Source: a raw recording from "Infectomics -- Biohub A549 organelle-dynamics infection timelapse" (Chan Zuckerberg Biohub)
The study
Live A549 human lung adenocarcinoma cells carrying fluorescent reporters are filmed over time on Mantis, a combined label-free and light-sheet microscope, with or without virus. With this marker the archive holds 30 fields of Zika infection at MOI 5 (five wells) and 6 uninfected control fields (well A2).

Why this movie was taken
It is one recording of a collection made to follow organelles during infection; it was not chosen for what it shows. This field is from well B2, Zika virus, MOI 5. Left panel: fluorescence, green = TOMM20 (mitochondria), magenta = pAL17 (viral infection reporter). From general knowledge, not the record: flavivirus sensors of this kind are anchored in the endoplasmic reticulum and move into the nucleus once the viral protease cuts them. Right panel: label-free phase of the same field, one plane. 61 frames, 30 min apart, 5 to 35 h after infection (taking the archive's 'hours post perturbation' as the first frame); virus was added before filming. 0.227 µm per pixel. Fluorescence is a projection that may not span the cells' whole depth, shown with gamma 0.7 and fixed contrast; the brightest parts can saturate. Bleaching, drift and focus are uncorrected.

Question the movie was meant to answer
Do the mitochondria, the infection reporter's level and location, and the cells' shape and number change between 5 and 35 h after Zika infection, and if so when and in which cells?

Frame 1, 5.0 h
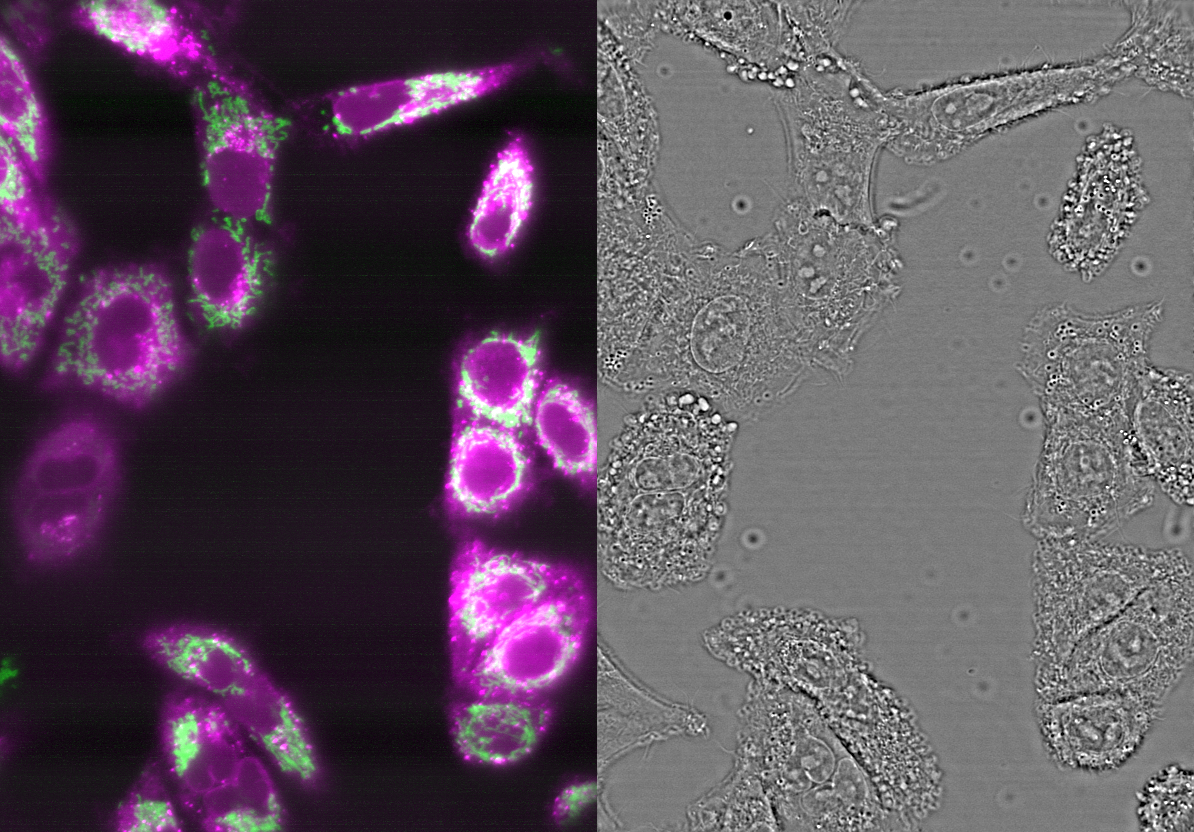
These are A549 lung epithelial cells, which mount interferon responses but support Zika replication. TOMM20, a receptor of the outer-membrane protein import machinery, marks mitochondria, which normally fuse, divide and travel along microtubules. Zika translates its polyprotein at the endoplasmic reticulum (ER) and remodels those membranes into replication sites. The viral NS2B-NS3 protease cuts that polyprotein and, if pAL17 works like a related ER-anchored sensor (PMC9640912), would also free the reporter to enter the nucleus. The film therefore tests when each cell builds up protease activity, and whether mitochondrial change or death follows.

At 5 h the cells are attached, in loose clusters around open substrate, with intact nuclei and nucleoli. Most mitochondria form threads and short tubules, spread through flat cells and packed around the nucleus in compact ones. The reporter is strong in the perinuclear cytoplasm, but many nuclei already carry a diffuse signal. Uninfected control fields of the same age show it too, so it is probably baseline leakage or out-of-focus light, though early cleavage in single cells cannot be excluded. Reporter level varies widely between cells, and one dim cell with two nuclei lacks clear TOMM20, so expression is uneven and each cell must be its own reference. A few cells, including an isolated narrow one, are already granular and blebbed at their edges, suggesting stress of unknown cause.

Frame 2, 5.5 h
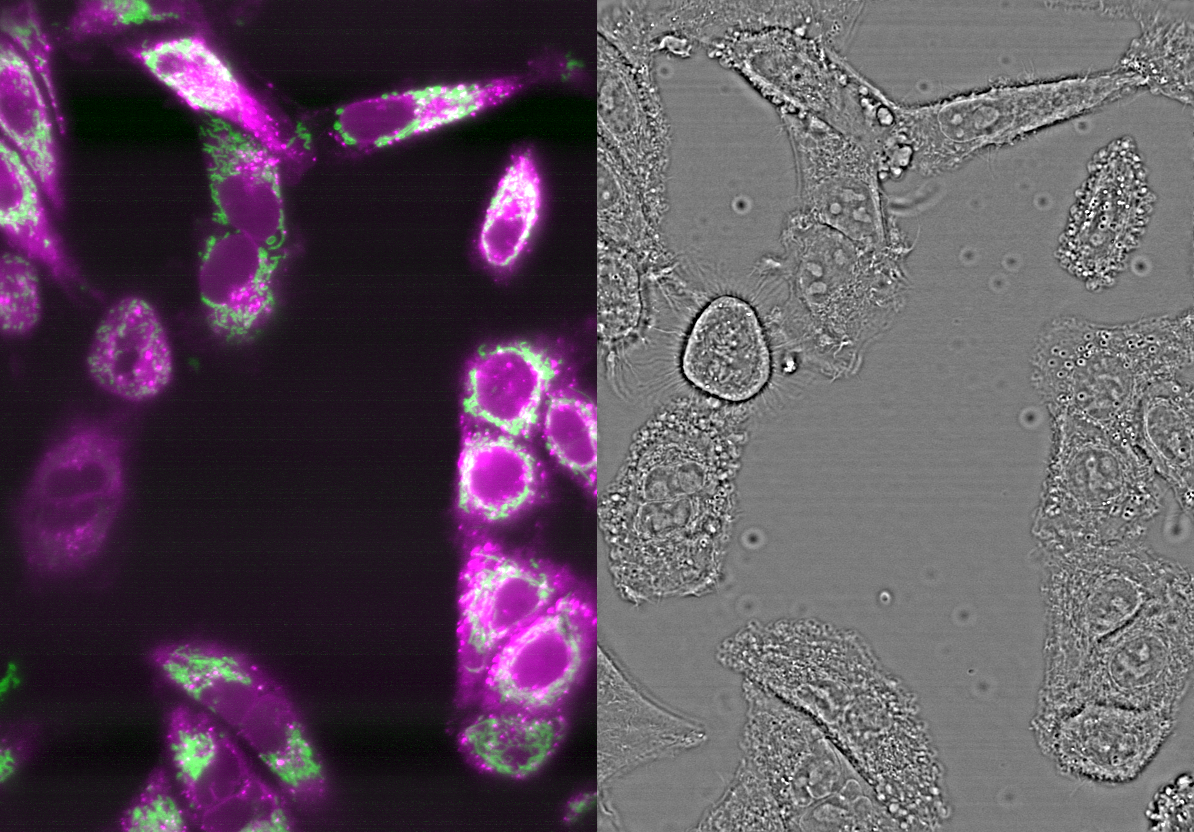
One flat cell in the left-hand cluster has probably entered mitosis. Within 30 minutes it drew into a smooth, phase-bright body, leaving fine retraction fibres anchored to the substrate. Its clear nuclear outline and nucleoli are gone, and an irregular central zone excludes both TOMM20 and the reporter, as condensed chromosomes would after nuclear envelope breakdown. Its mitochondria are now short pieces scattered around that zone. In other cells, CDK1–cyclin B drives this kind of fragmentation through the fission protein Drp1, so here it need not mean viral damage. Early death also rounds cells, but the smooth, unblebbed surface favours division; daughters would settle it.

The reporter's fall in this cell's centre is therefore probably a mitotic effect and says nothing about protease. Elsewhere, nuclear reporter shows no clear rise and mitochondria remain mostly tubular. A strongly labelled cell has crept along its neighbours into the upper cluster, and the isolated blebbed cell persists, still attached.

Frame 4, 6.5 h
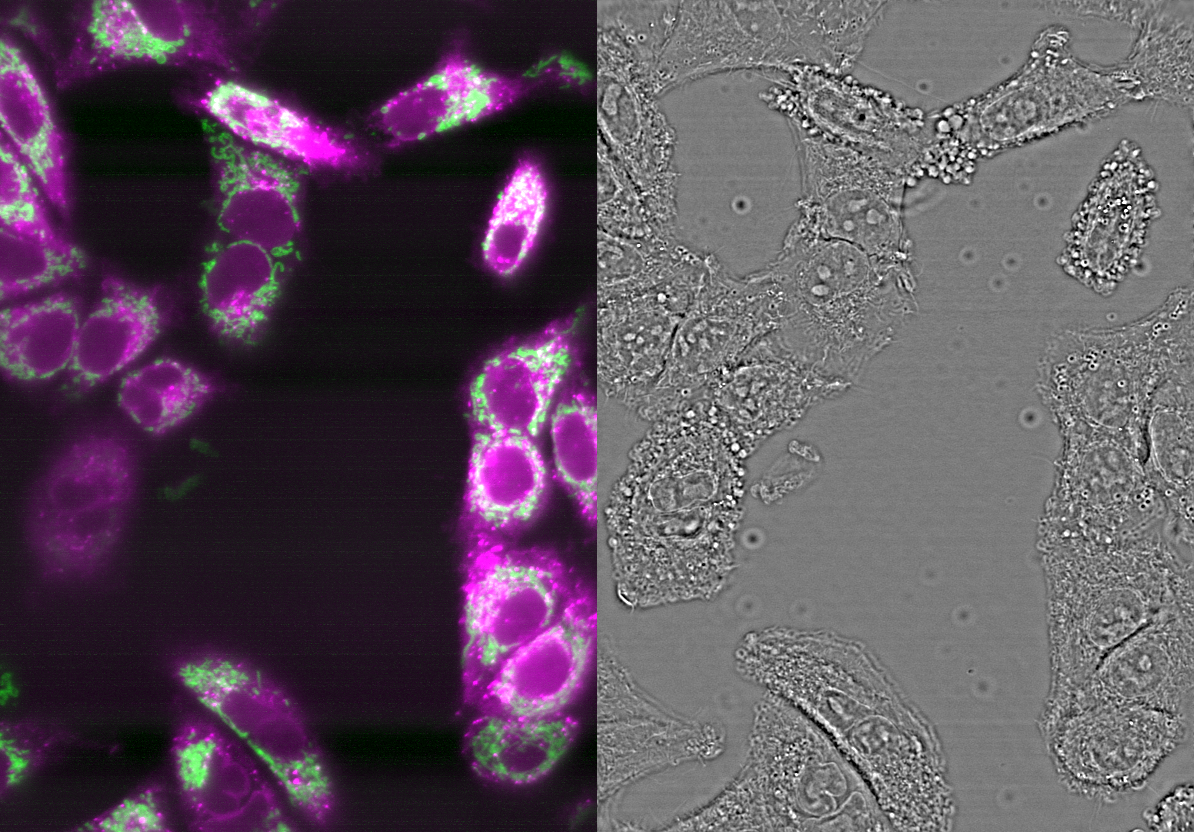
The rounded cell has completed mitosis, which settles the earlier doubt about death. By 6.0 h it had split into two daughters, one already elongating and the other still round. By 6.5 h both are flattening onto the substrate, with clear nuclei ringed by short, tubular mitochondria. So its scattered mitochondria were passed to both daughters and are gathering around the new nuclei, as expected when Cdk1 activity falls. The reporter gathers beside each nucleus, and a diffuse signal fills the reformed nuclei. That fits re-entry of a soluble fraction, or light from above and below, and need not reflect protease.

Two cells meeting in the upper cluster now look more stressed. One has shortened from a long spindle, and both carry more blebs, densest where their ends meet. Their mitochondria stay bright and crowded and their nuclei remain visible, so this is retraction with blebbing, not established death. Elsewhere nuclear reporter and mitochondria show no clear change, so a field-wide infection response is not yet evident.

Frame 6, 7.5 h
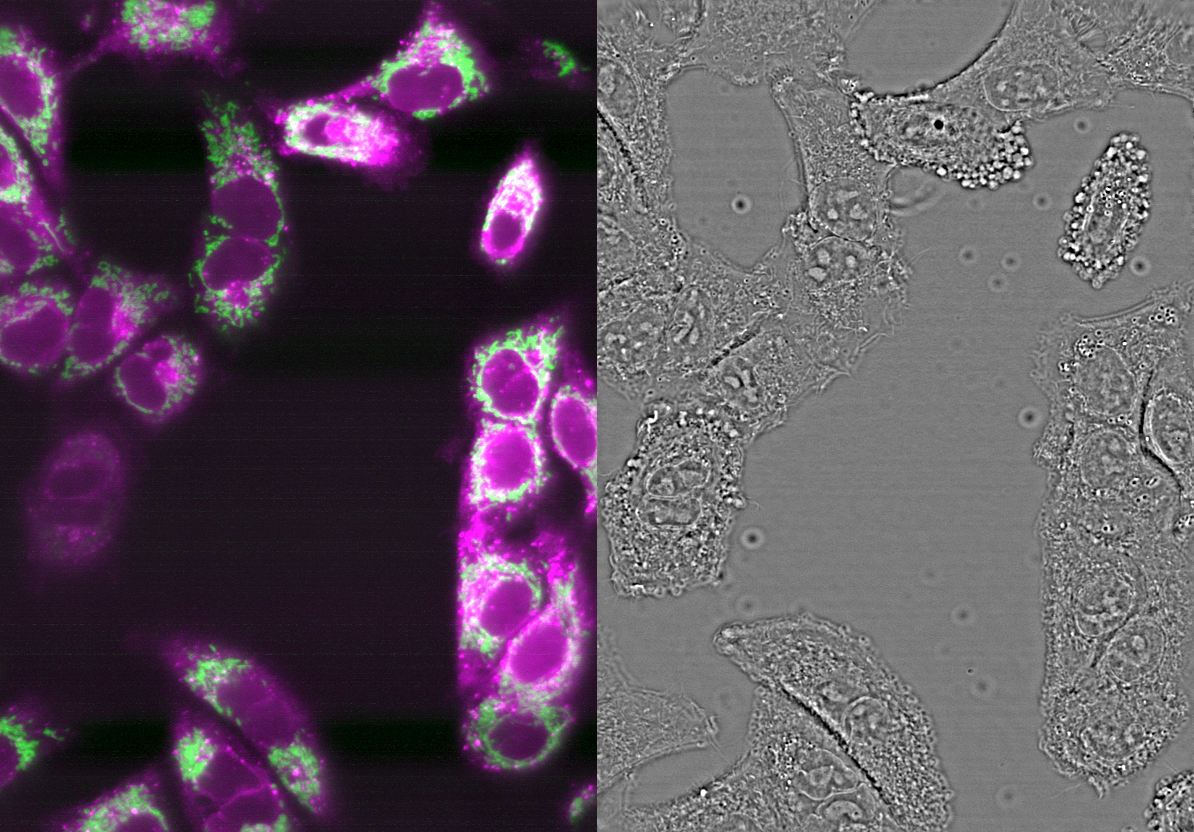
The upper-cluster contact has rearranged, and one of its two blebbing cells has recovered. The right-hand cell has lost the blebs at its end and spread into a broader, smoother-edged shape, with its nucleus intact and TOMM20-labelled mitochondria around it. Blebs form when actomyosin pressure lifts membrane off a weak cortex, and they heal when the cortex reassembles, so its earlier stress was reversible and was not early death.

The strongly labelled partner has crept on along the cluster, with its blebs now densest on the advancing side, where reporter-rich cytoplasm projects beyond the mitochondria. It may be moving by bleb-assisted or weakly adherent crawling, though chronic stress remains possible. The flat cell behind it has extended into the vacated space, carrying mitochondria with it.

A small TOMM20-containing fragment beside the dim binucleate cell disappeared by 7.0 h, probably by detaching. The isolated blebbed cell persists, its nucleus still much dimmer in reporter than its cytoplasm. No cell shows a clear nuclear rise, so the reporter gives no evidence yet of increasing protease activity.

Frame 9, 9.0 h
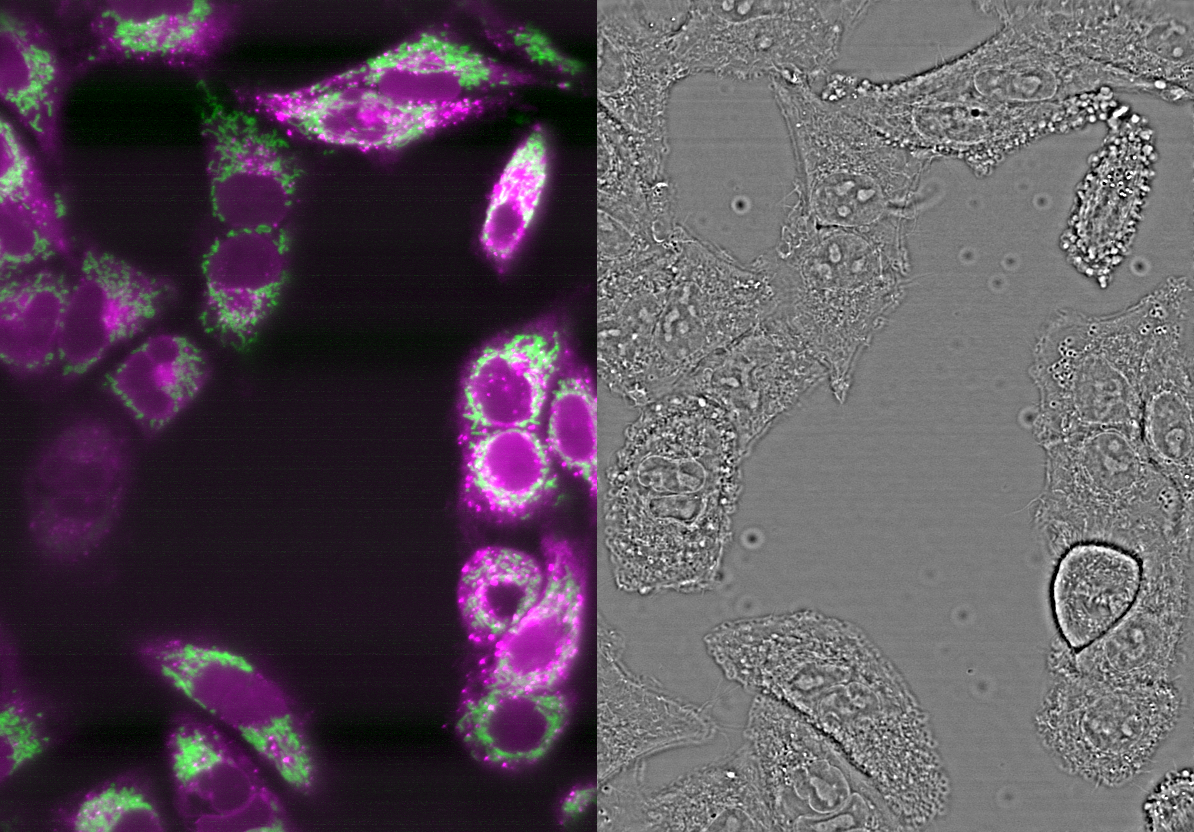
A second cell, in the right-hand column, has probably entered mitosis. Between 8.5 and 9.0 h it pulled in from its neighbours into a phase-bright body and lost its nuclear outline. TOMM20-labelled mitochondria now surround a central zone that excludes them and the reporter, probably condensed chromosomes. The reporter that filled its nucleus has therefore dispersed with envelope breakdown, as in the first division. Virus exposure has not stopped cells in this field from entering mitosis, though whether this cell is infected is unknown.

The strongly labelled upper cell has also recovered from blebbing. It flattened alongside its neighbour, its nucleus became broader and clearer, and its crowded mitochondria spread out around it. By 9.0 h it had extended a still-blebbed process that touches the isolated cell. This favours a reversible, weakly adherent state over chronic stress, and its lower brightness partly reflects thinning. The isolated cell stays blebbed and its nucleus reporter-poor. No interphase nucleus shows a clear rise, so protease activity remains undetected.

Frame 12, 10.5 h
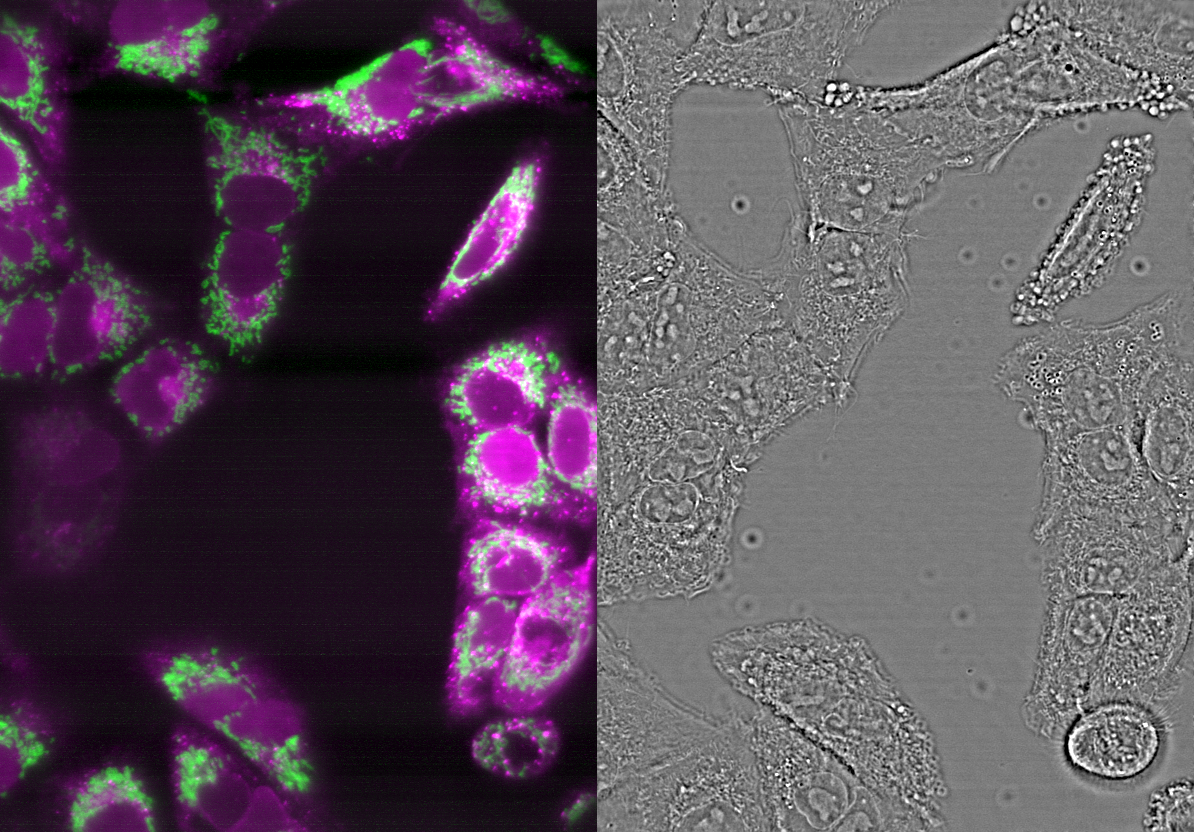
The right-hand column is still proliferating. The cell that rounded at 9.0 h had split into two daughters by 9.5 h. Both had flattened by 10.0 h, with reformed nuclei and TOMM20-labelled mitochondria packed around them, confirming mitosis. By 10.5 h the cell at the column's base has rounded, its mitochondria scattered as short pieces around a reporter-poor centre, so it is probably in mitosis too. A strongly labelled neighbour has lost its evenly filled nucleus and may be following.

One interphase nucleus above the daughters now carries visibly more reporter, while the adjoining nucleus stays dim. This makes it the first candidate for protease-driven release, though its nucleus was already brighter, and expression or focus could contribute. Its mitochondria remain tubular.

The isolated cell let go of its upper neighbour and pushed out a reporter-rich, mitochondria-free protrusion at its opposite end, then elongated behind it. The binucleate cell also lost its surface granularity and spread. Both therefore look reversibly rounded rather than dying.

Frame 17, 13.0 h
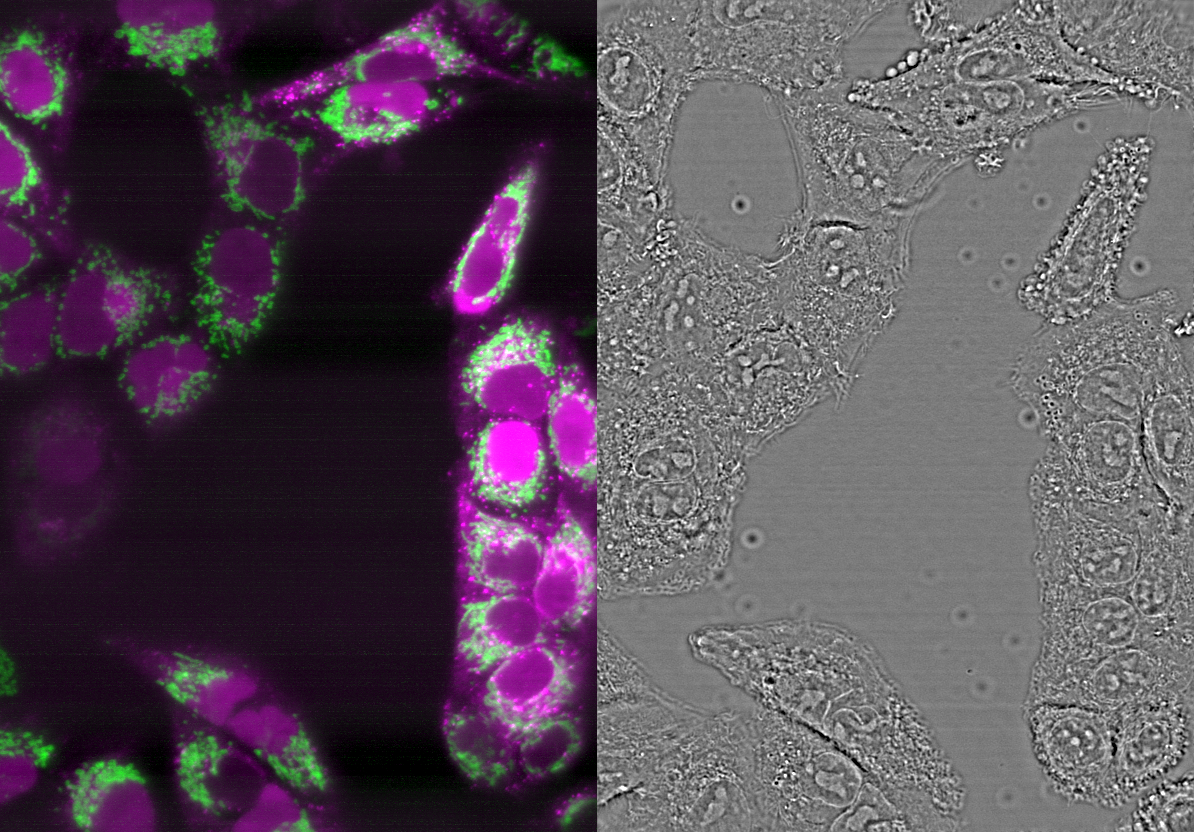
The reporter is now moving from cytoplasm to nucleus in the candidate cell of the right-hand column, which strengthens the case for protease activity. Its nucleus brightened until it saturated at about 12.5 h, while reporter around its TOMM20-labelled mitochondria faded, taking the nuclear-to-cytoplasmic ratio from about 0.8 at 9.0 h to at least 2. Higher expression or flattening alone should not deplete the cytoplasm, so cleavage and nuclear import are probable; a related sensor starts entering nuclei about 8 h into dengue infection (PMC9640912). The nucleus just above stays dim, so the switch is cell by cell. It is also under way in the lower-left cluster, where two adjoining nuclei have brightened by roughly 45% since 10 h as the granular reporter beside them halved. The candidate's mitochondria remain short tubules around an intact nucleus, so reporter release comes before any obvious mitochondrial collapse.

Both suspected mitoses were real. By 11.0 h the base cell had split and its strongly labelled neighbour was pinching in two, passing mitochondria to both halves. The neighbour's daughters flattened by about 12 h with moderately filled nuclei; the base daughters are slower and still partly rounded at 13.0 h.

In the upper pair, the cell with crowded mitochondria has a brighter nucleus, but it has also repositioned beside its neighbour, so cleavage there is uncertain.

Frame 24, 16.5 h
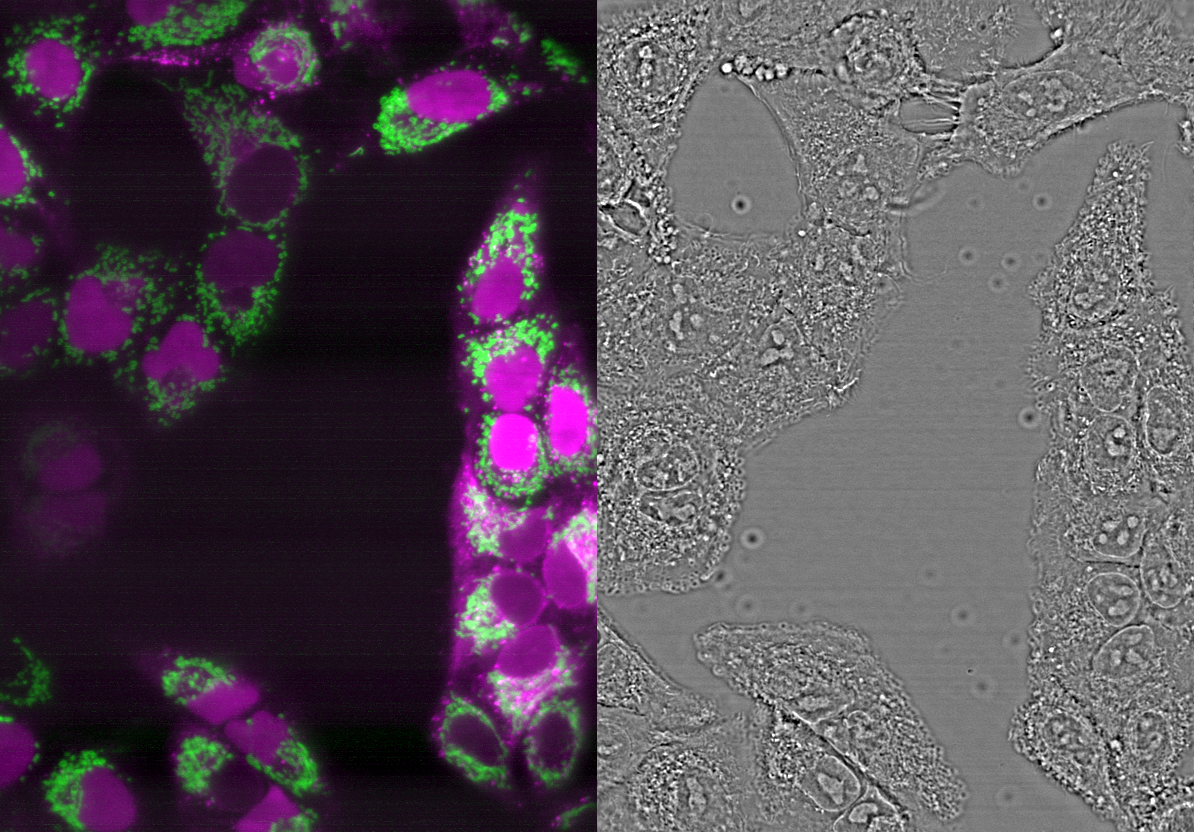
Reporter release is spreading cell by cell, consistent with more cells reaching enough protease activity. The formerly isolated cell joined the column's top and flattened by 14–15 h. Its cytoplasmic reporter then fell while its nucleus stayed bright, reversing the earlier contrast. Flattening dims all signal, but this loss is mainly cytoplasmic, so cleavage is probable. The dim nucleus above the first candidate has now brightened as its surrounding reporter faded, and the neighbour beside them has a near-saturated nucleus. In the left-hand cluster, two cells have lost much of their juxtanuclear reporter to filled nuclei. The lower of the two dim cells above them shows the same shift faintly: since 11 h its juxtanuclear reporter has fallen about fourfold while its nucleus held steady, whereas the upper dim cell keeps the cytoplasmic pattern. Several lower-left nuclei are filled too.

The crowded-mitochondria cell in the upper pair kept its nuclear signal after separating from its partner, making cleavage there more likely. Lower column cells still hold reporter beside their nuclei, and the base daughters' nuclei remain dim.

Mitochondria in the switched cells are still discrete short tubules, without collapse. The upper partner contracted after 15.5 h, gathering its mitochondria into a ring around a reporter-containing centre; stress, detachment or early mitosis could explain this.

